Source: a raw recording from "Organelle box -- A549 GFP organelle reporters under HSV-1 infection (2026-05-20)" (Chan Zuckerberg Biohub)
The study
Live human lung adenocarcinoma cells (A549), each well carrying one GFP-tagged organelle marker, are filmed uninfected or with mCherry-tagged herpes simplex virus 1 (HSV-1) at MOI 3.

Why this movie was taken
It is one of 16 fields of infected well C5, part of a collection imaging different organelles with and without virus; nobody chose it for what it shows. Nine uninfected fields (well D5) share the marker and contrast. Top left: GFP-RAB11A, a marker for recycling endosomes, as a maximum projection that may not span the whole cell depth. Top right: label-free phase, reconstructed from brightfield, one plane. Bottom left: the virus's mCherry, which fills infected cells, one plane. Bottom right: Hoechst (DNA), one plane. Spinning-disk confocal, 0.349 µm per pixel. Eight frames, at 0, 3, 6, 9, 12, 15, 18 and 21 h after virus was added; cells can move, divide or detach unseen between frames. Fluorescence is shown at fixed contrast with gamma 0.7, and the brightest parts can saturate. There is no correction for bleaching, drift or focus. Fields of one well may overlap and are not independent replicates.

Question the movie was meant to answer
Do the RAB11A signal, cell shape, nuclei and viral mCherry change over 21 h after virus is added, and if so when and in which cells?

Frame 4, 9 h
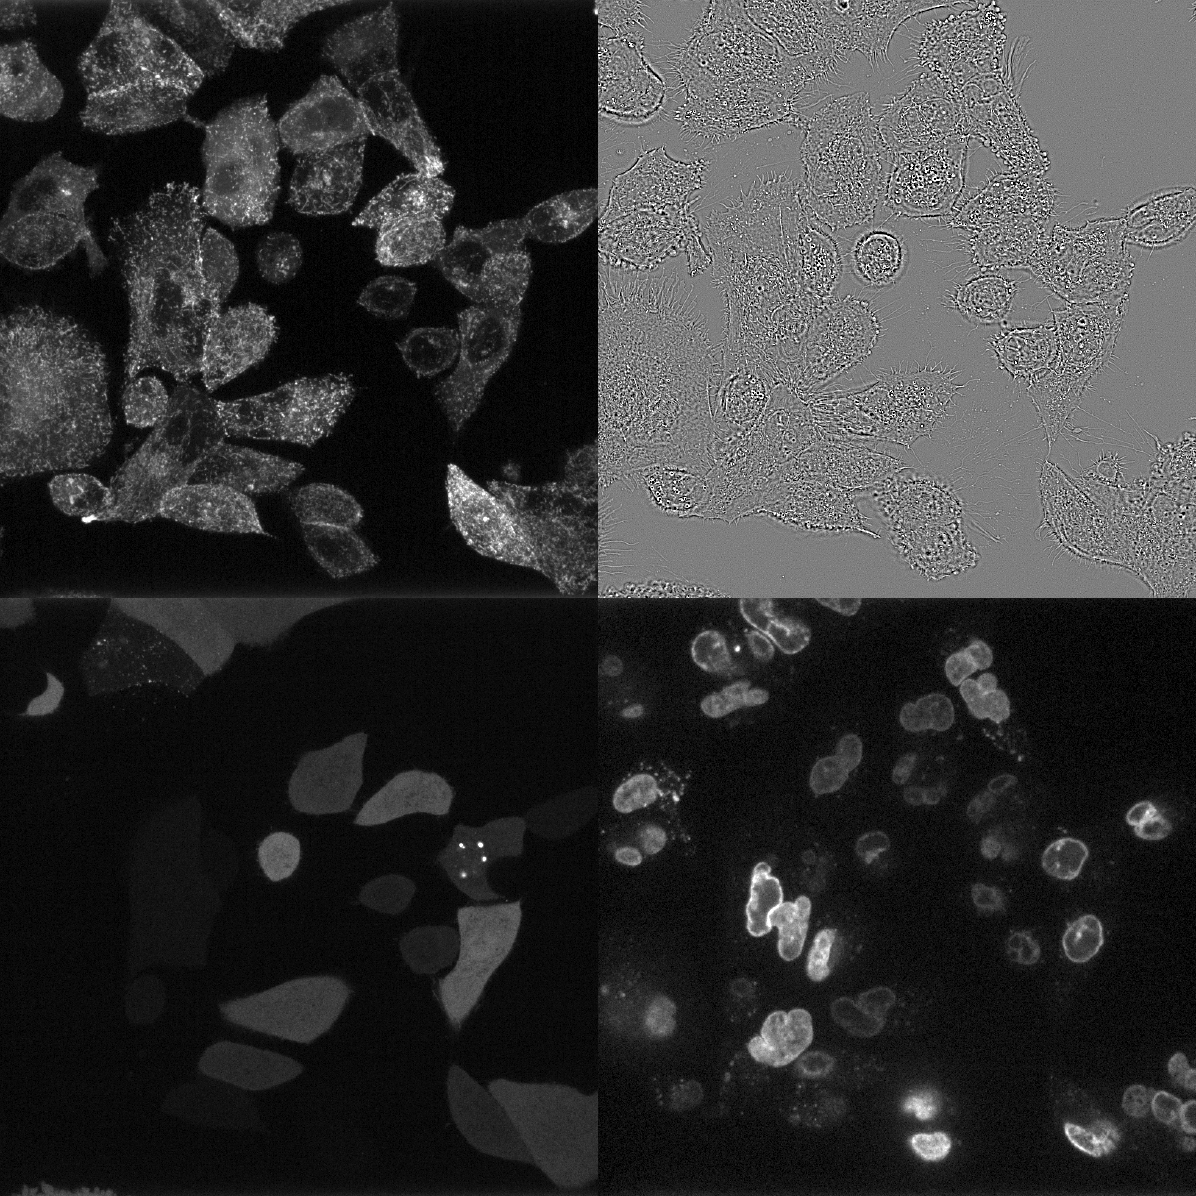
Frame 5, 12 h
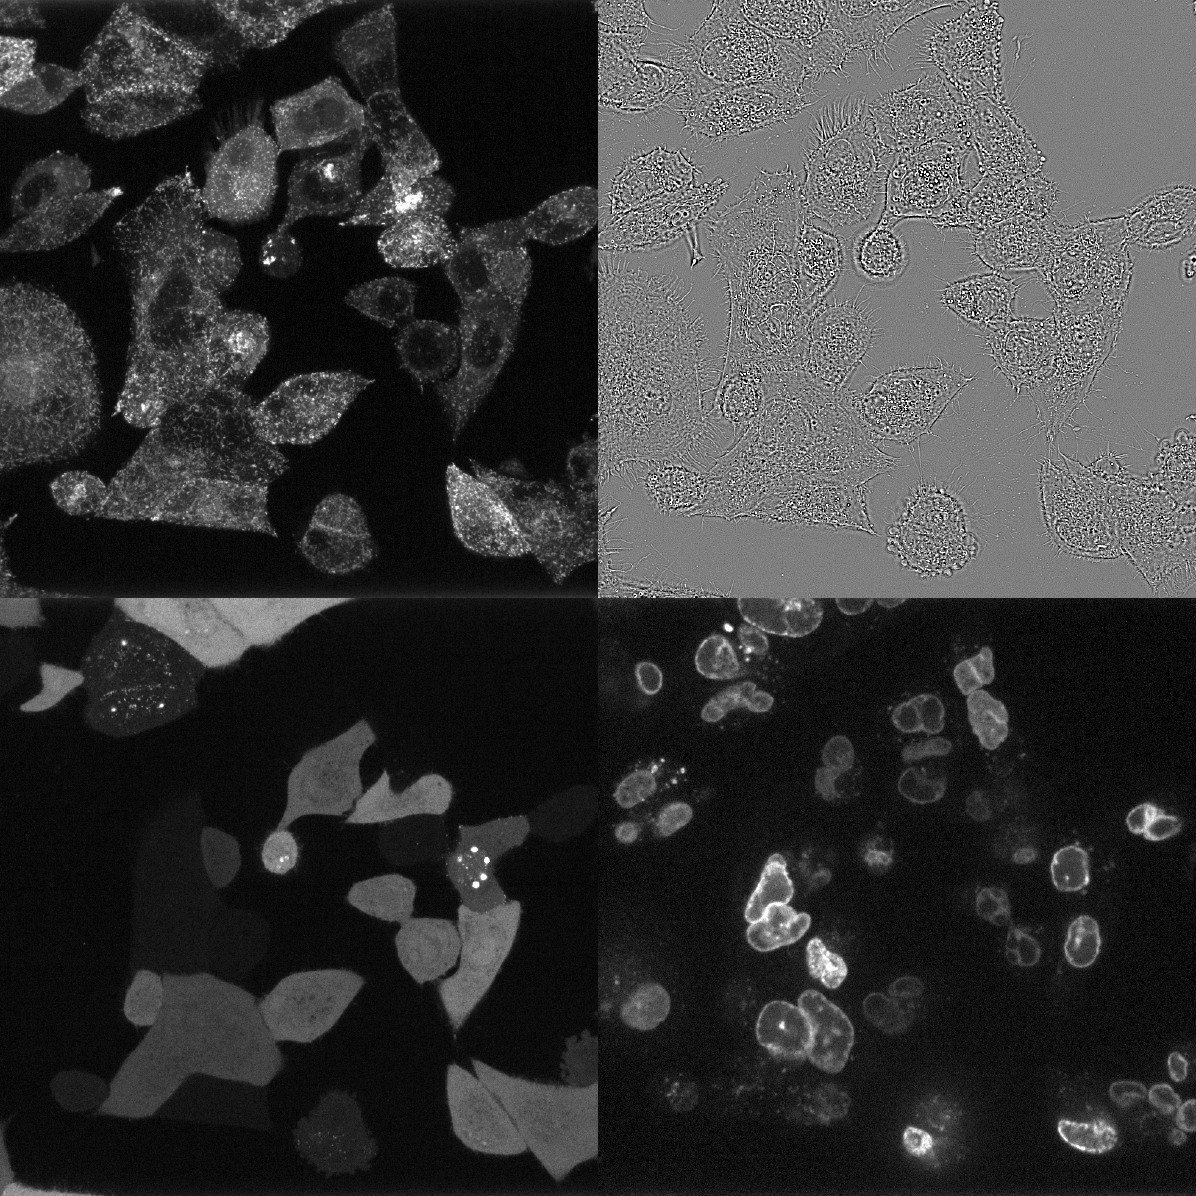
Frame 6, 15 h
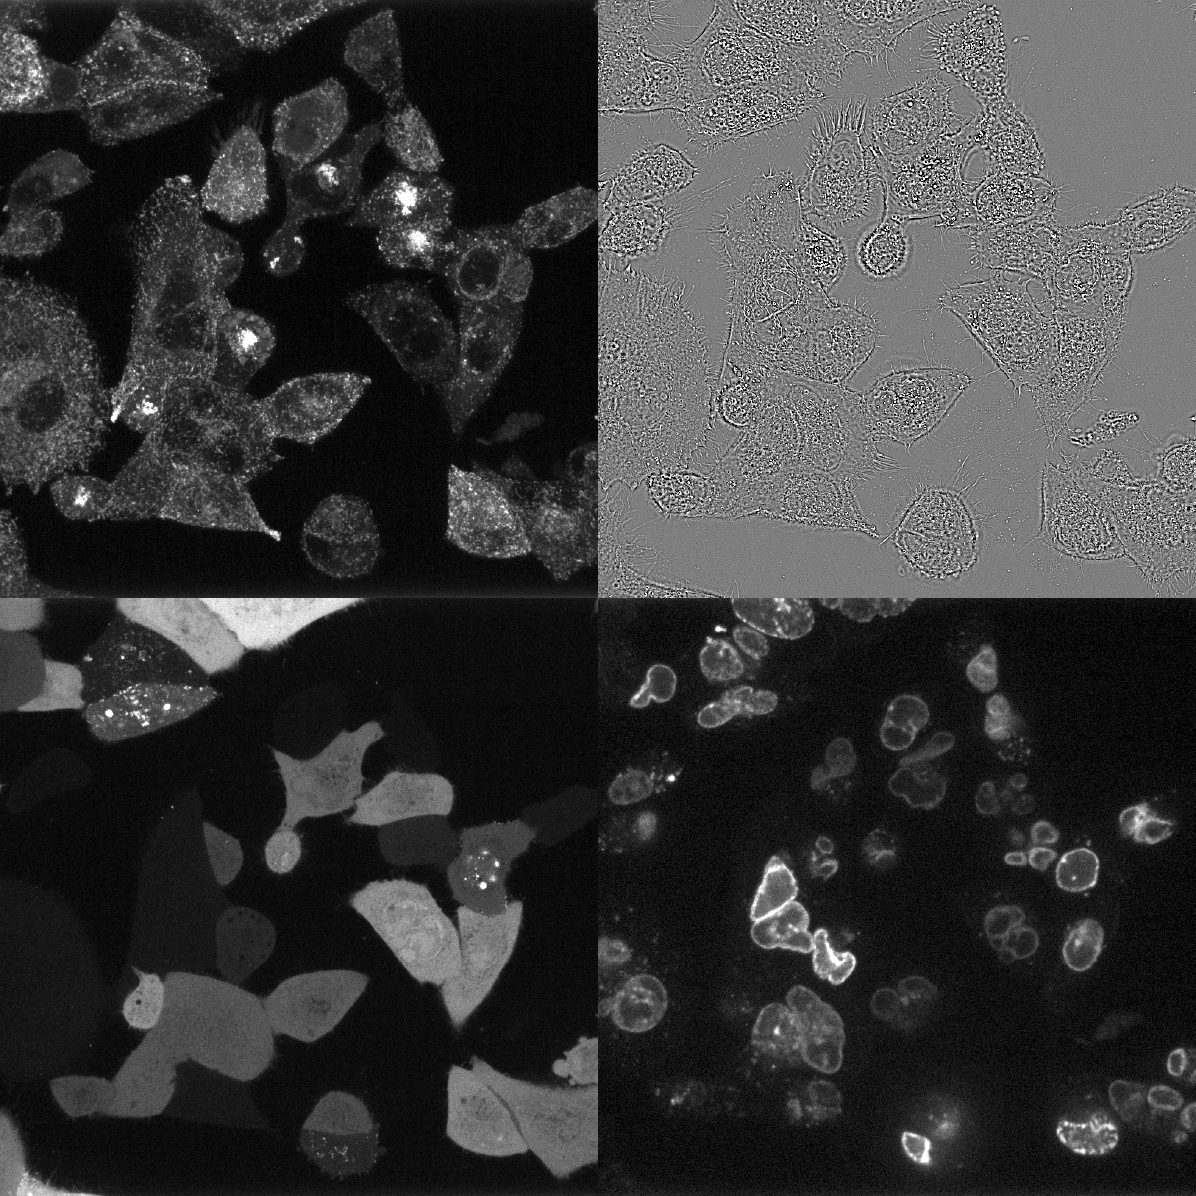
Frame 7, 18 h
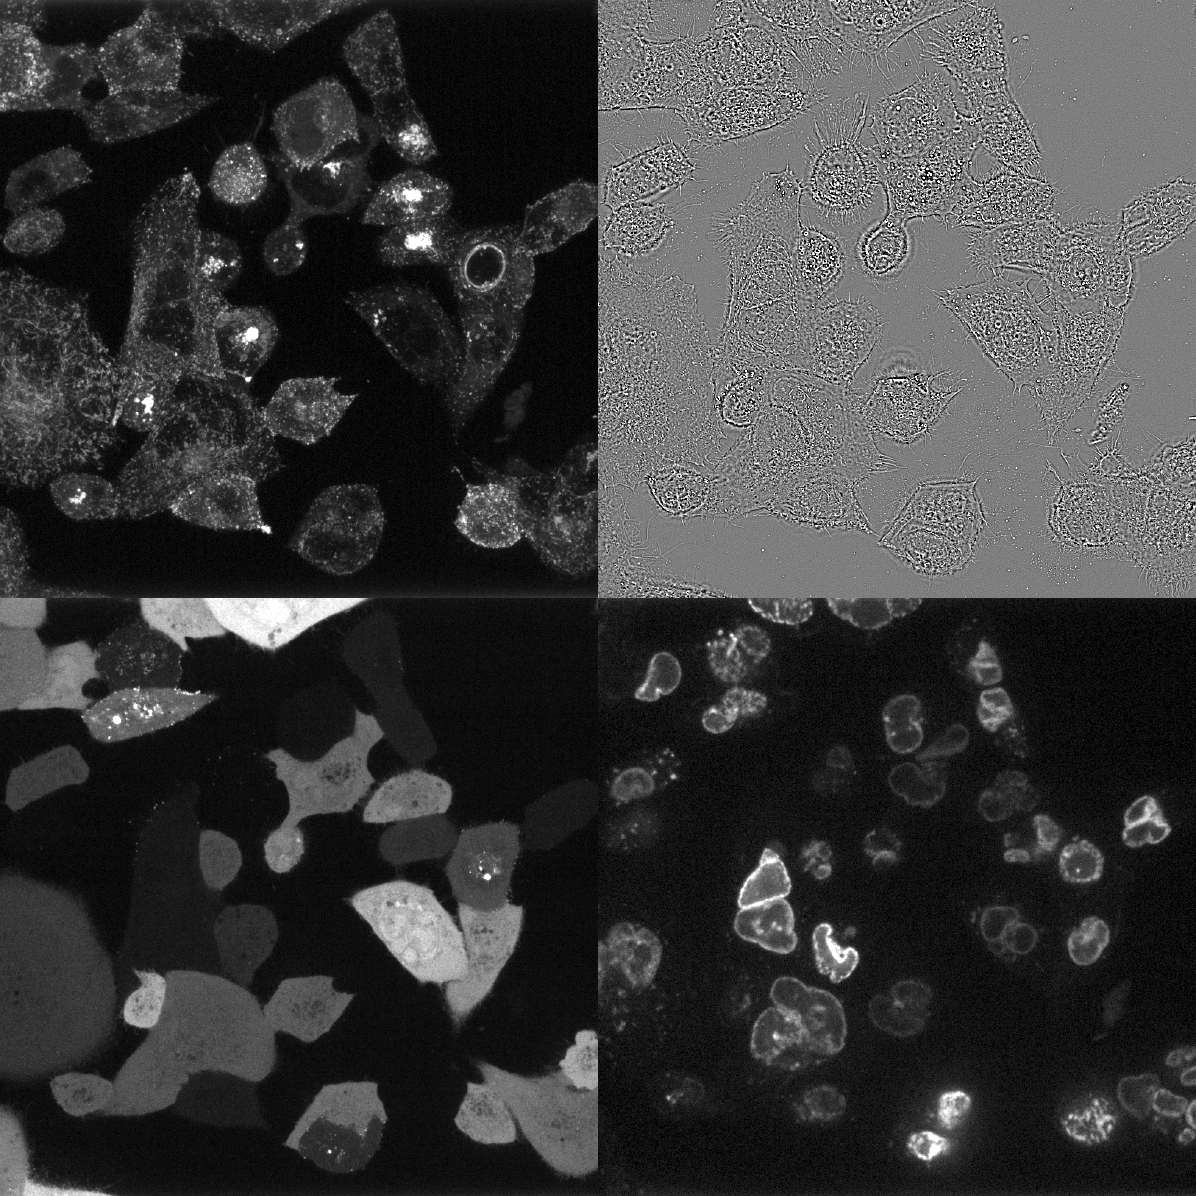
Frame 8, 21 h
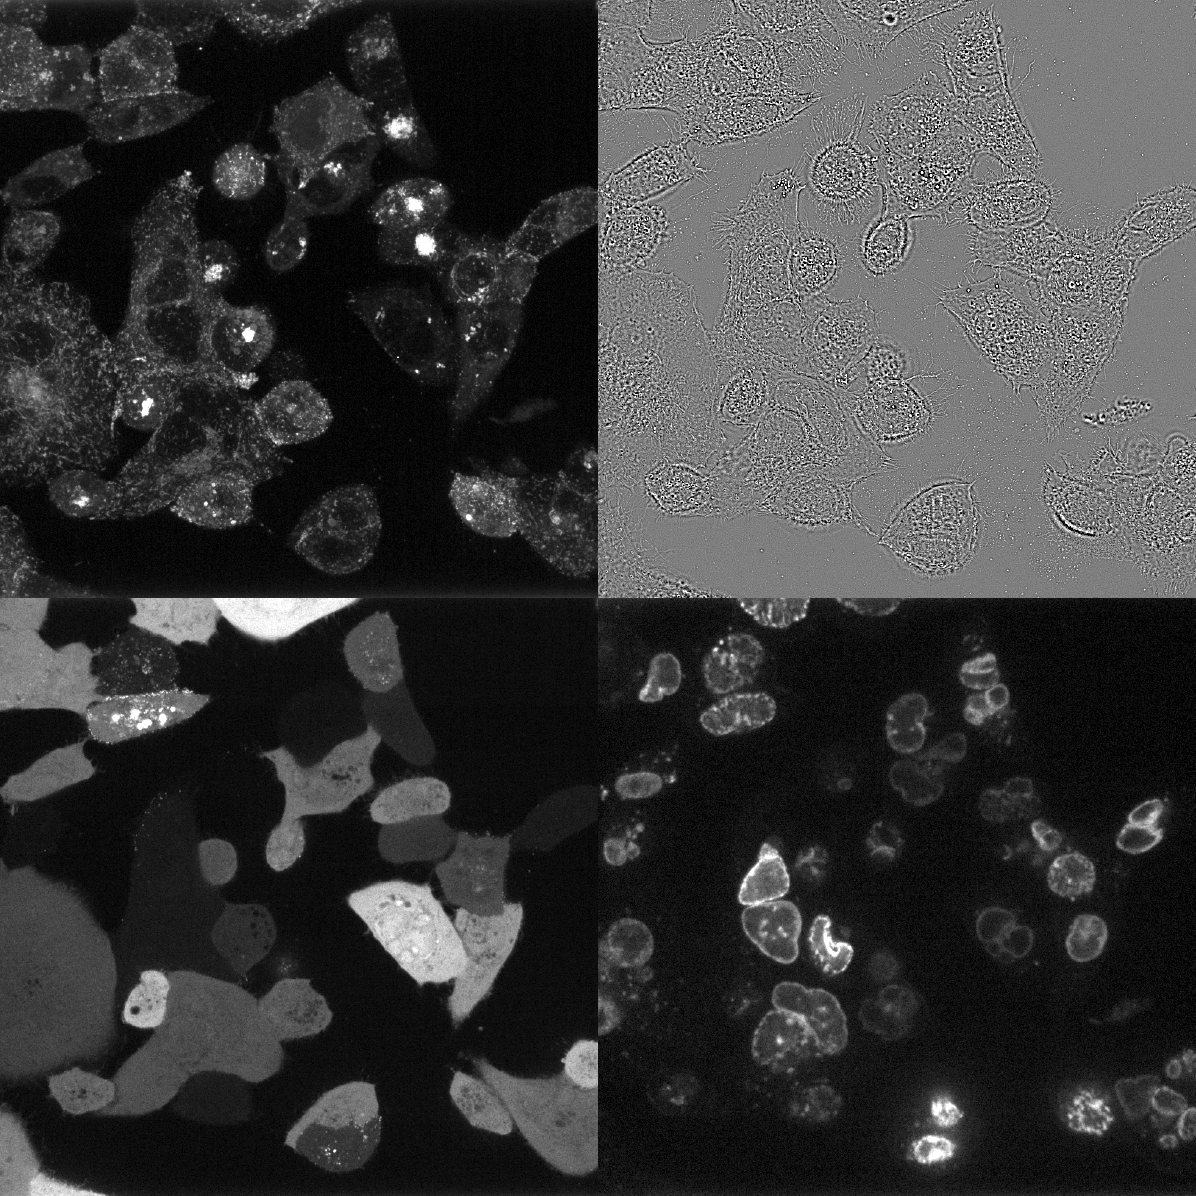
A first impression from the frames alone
Bright mCherry spots lie over a nucleus that later gains a RAB11A ring; spots and ring are both largely lost by 21 h. Seen: this cell carries a few very bright mCherry spots at 9-15 h, essentially one at 18 h, and only faint speckle at 21 h, while its diffuse mCherry persists. By approximate registration of the panels, the spots overlie the Hoechst nucleus, and the sharp RAB11A ring at 18 h surrounds the same nucleus. By 21 h the ring has dispersed and the chromatin is more speckled. The notes treat spots, ring and chromatin separately and suggest cytoplasmic aggregates or lysosomes. Inference: the spots may be intranuclear mCherry condensates or inclusions, or may sit in an indentation of the envelope. The joint loss within one 3 h step would fit a change in nuclear-envelope integrity. Lysosomal spots above the nucleus and a focus shift remain possible.

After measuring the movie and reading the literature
Bright viral-reporter spots lie over infected nuclei
In one herpes-infected lung cell, bright red virus-reporter spots lie within the outline of the nucleus and fade over nine hours while a ring of a recycling-endosome marker forms around that nucleus and then thins; similar spots occur in roughly ten other nuclei, but the ring was clearly seen in this one only, so nothing here shows that the two are linked.

The first reader proposed that bright mCherry spots in one HSV-1 infected cell belong to its nucleus, and that they are lost together with a RAB11A ring. The first part is supported; the joint loss is not. The decisive tests, z-stacks of every channel with envelope, lysosome and chaperone markers, cannot be run on these files.

The panels register to 0-3 px. At 9 h all four large spots have centres 2.0-2.7 µm inside the Hoechst edge, and later ones also lie within the rim, some touching it. mCherry and Hoechst are single confocal slices, so projection did not create this overlap, but a fold of the envelope or an organelle just above the nucleus remains possible. Spots over nuclei occur in all three other infected fields opened. Of 661 spot detections at 9-21 h, 457 (69%) fall over nuclei, which cover 32-39% of mCherry-positive area; 204 do not.

The timing differs from the report. Spot excess peaks at 12 h and falls over three intervals (154k, 112k, 71k, 15k; the early values are minima because of saturation). The RAB11A contour is faint at 15 h, strongest at 18 h and broken at 21 h. At 21 h its ridge score, 2.46, is within the control range, so its persistence rests on the profile and the eye. GFP is a maximum projection: a sharp edge-following ring at 18 h is unlikely to come from projection alone, but GFP apparently inside the nucleus at 21 h could. Chromatin breaks up at 18 h, when the ring is brightest.

Nor do the features travel together. Spot-bearing nuclei have no higher ring score than others (1.31 against 1.38, p = 0.33), and only 1 of about 11 nuclei with three or more spots has a clear ring. A nearby nucleus has speckled chromatin and, by eye, still has large spots at 21 h without a ring.

A leaky envelope is not excluded. Against it, the stricter nuclear/cytoplasmic ratio does not fall steadily, and spot loss precedes the ring's peak. Movement of this nucleus in z may explain part of the last step: it shifts about 5 µm and its outline grows from 18 to 21 h, although field and neighbour sharpness stay flat.

Known biology covers most of this. HSV-1 nuclear bodies take up a GFP-tagged misfolded protein (PMC2752995), and chromatin is pushed to the rim and later loosens (PMC8673650). Whether these spots are such bodies is inference. Rab11 is known in HSV-1 envelopment (PMC8262985); a RAB11A nuclear ring was not found in print, and its cause is untested in the one cell that shows it.

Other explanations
1. Loss of envelope integrity. For: GFP inside the nuclear outline rises at 21 h (26-35 to 63-76); nuclear/cytoplasmic mCherry falls 2.1 to 1.1. Against: with own-cell cytoplasm the ratio is 1.3, 1.6, 1.6, 1.2, 1.3, not a steady fall; spot loss starts before the ring peaks; GFP is a projection and may show puncta above the nucleus; free mCherry crosses pores (established). About 10%; untested.
2. Focus or movement of the nucleus in z. For: single planes; the target's centre moves about 15 px (5 µm) and its outline grows 217 to 258 µm² from 18 to 21 h, and its interior DNA rises. Against: field and neighbour contrast are flat at 18-21 h (0.247/0.245; 0.183/0.180), which does not exclude this nucleus alone moving; spots fade over three intervals. About 20% as main cause of the loss; a part in the last step is likely enough.
3. Lysosomal or cytoplasmic spots, or spots in an envelope pocket. For: 31% of detections lie outside nuclei. Against: the target's large spots stay inside the rim through 18 h. About 25% together.
4. Capsid clusters from a capsid fusion. Against: the record says mCherry fills cells. About 10%.
5. Registration or bleed-through. Against: 0-3 px offset; spots absent from GFP and Hoechst. Under 3%.

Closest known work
Nearest, passages opened: PMC2752995. HSV-1 VICE domains are nuclear foci that hold misfolded protein, including a GFP-tagged model substrate, at MOI 10 in Vero cells. Same: fluorescent protein in discrete nuclear bodies during HSV-1 infection. Differs: fixed cells, misfolded substrate, Hsc70 marker, foci from 2-3 h. Left as new: only a live time course of reporter spots in one A549 cell and an unexplained RAB11A ring.
PMC12204162 (passages opened): HSV-1 nuclear aggregates/VICE domains hold ribosomal proteins; no reporter spots or RAB11A ring in passages read.
PMC8673650 (passages opened): VP26-mCherry HSV-1 with Hoechst; chromatin marginalised by 8 h, more permeable at 12 h. Same: rim then loosening. Differs: capsid fusion, no RAB11A.
PMC6584977 (passages opened): HSV-1 nuclear pore and envelope impairment; structural, no RAB11A.
PMC8262985 (passages opened): Rab11 among Rabs needed for HSV-1 envelopment; no nuclear ring in passages read.
PMC3435242 (abstract only): ESCRT/Alix at the nuclear rim with EBV BFRF1.
Four searches for RAB11 at the nuclear envelope in infection gave no match in titles and abstracts.

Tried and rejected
Ring versus spots: 27 nucleus-frames with two or more spots (median ring score 1.31) against 178 without (1.38), p = 0.33; 205 control nucleus-frames 1.27. Nuclei recur over frames, so p is only indicative, and late loss of spots counts as none. By position, the nuclei with three or more spots are about 11 distinct ones; only the target has a clear ring.
Other high ring scores that were viewed were small round cells, bright clusters, or a mitotic control cell. Several scores of 2.3-2.7, including one control at 2.41, were not viewed individually, so a faint ring elsewhere is not excluded. An earlier score confused cell edges with rings. First target measurement failed at 6 h, redone.
Joint loss in one 3 h step was rejected by the time course. Diffuse nuclear/cytoplasmic mCherry could not be used field-wide because neighbours contaminate it.

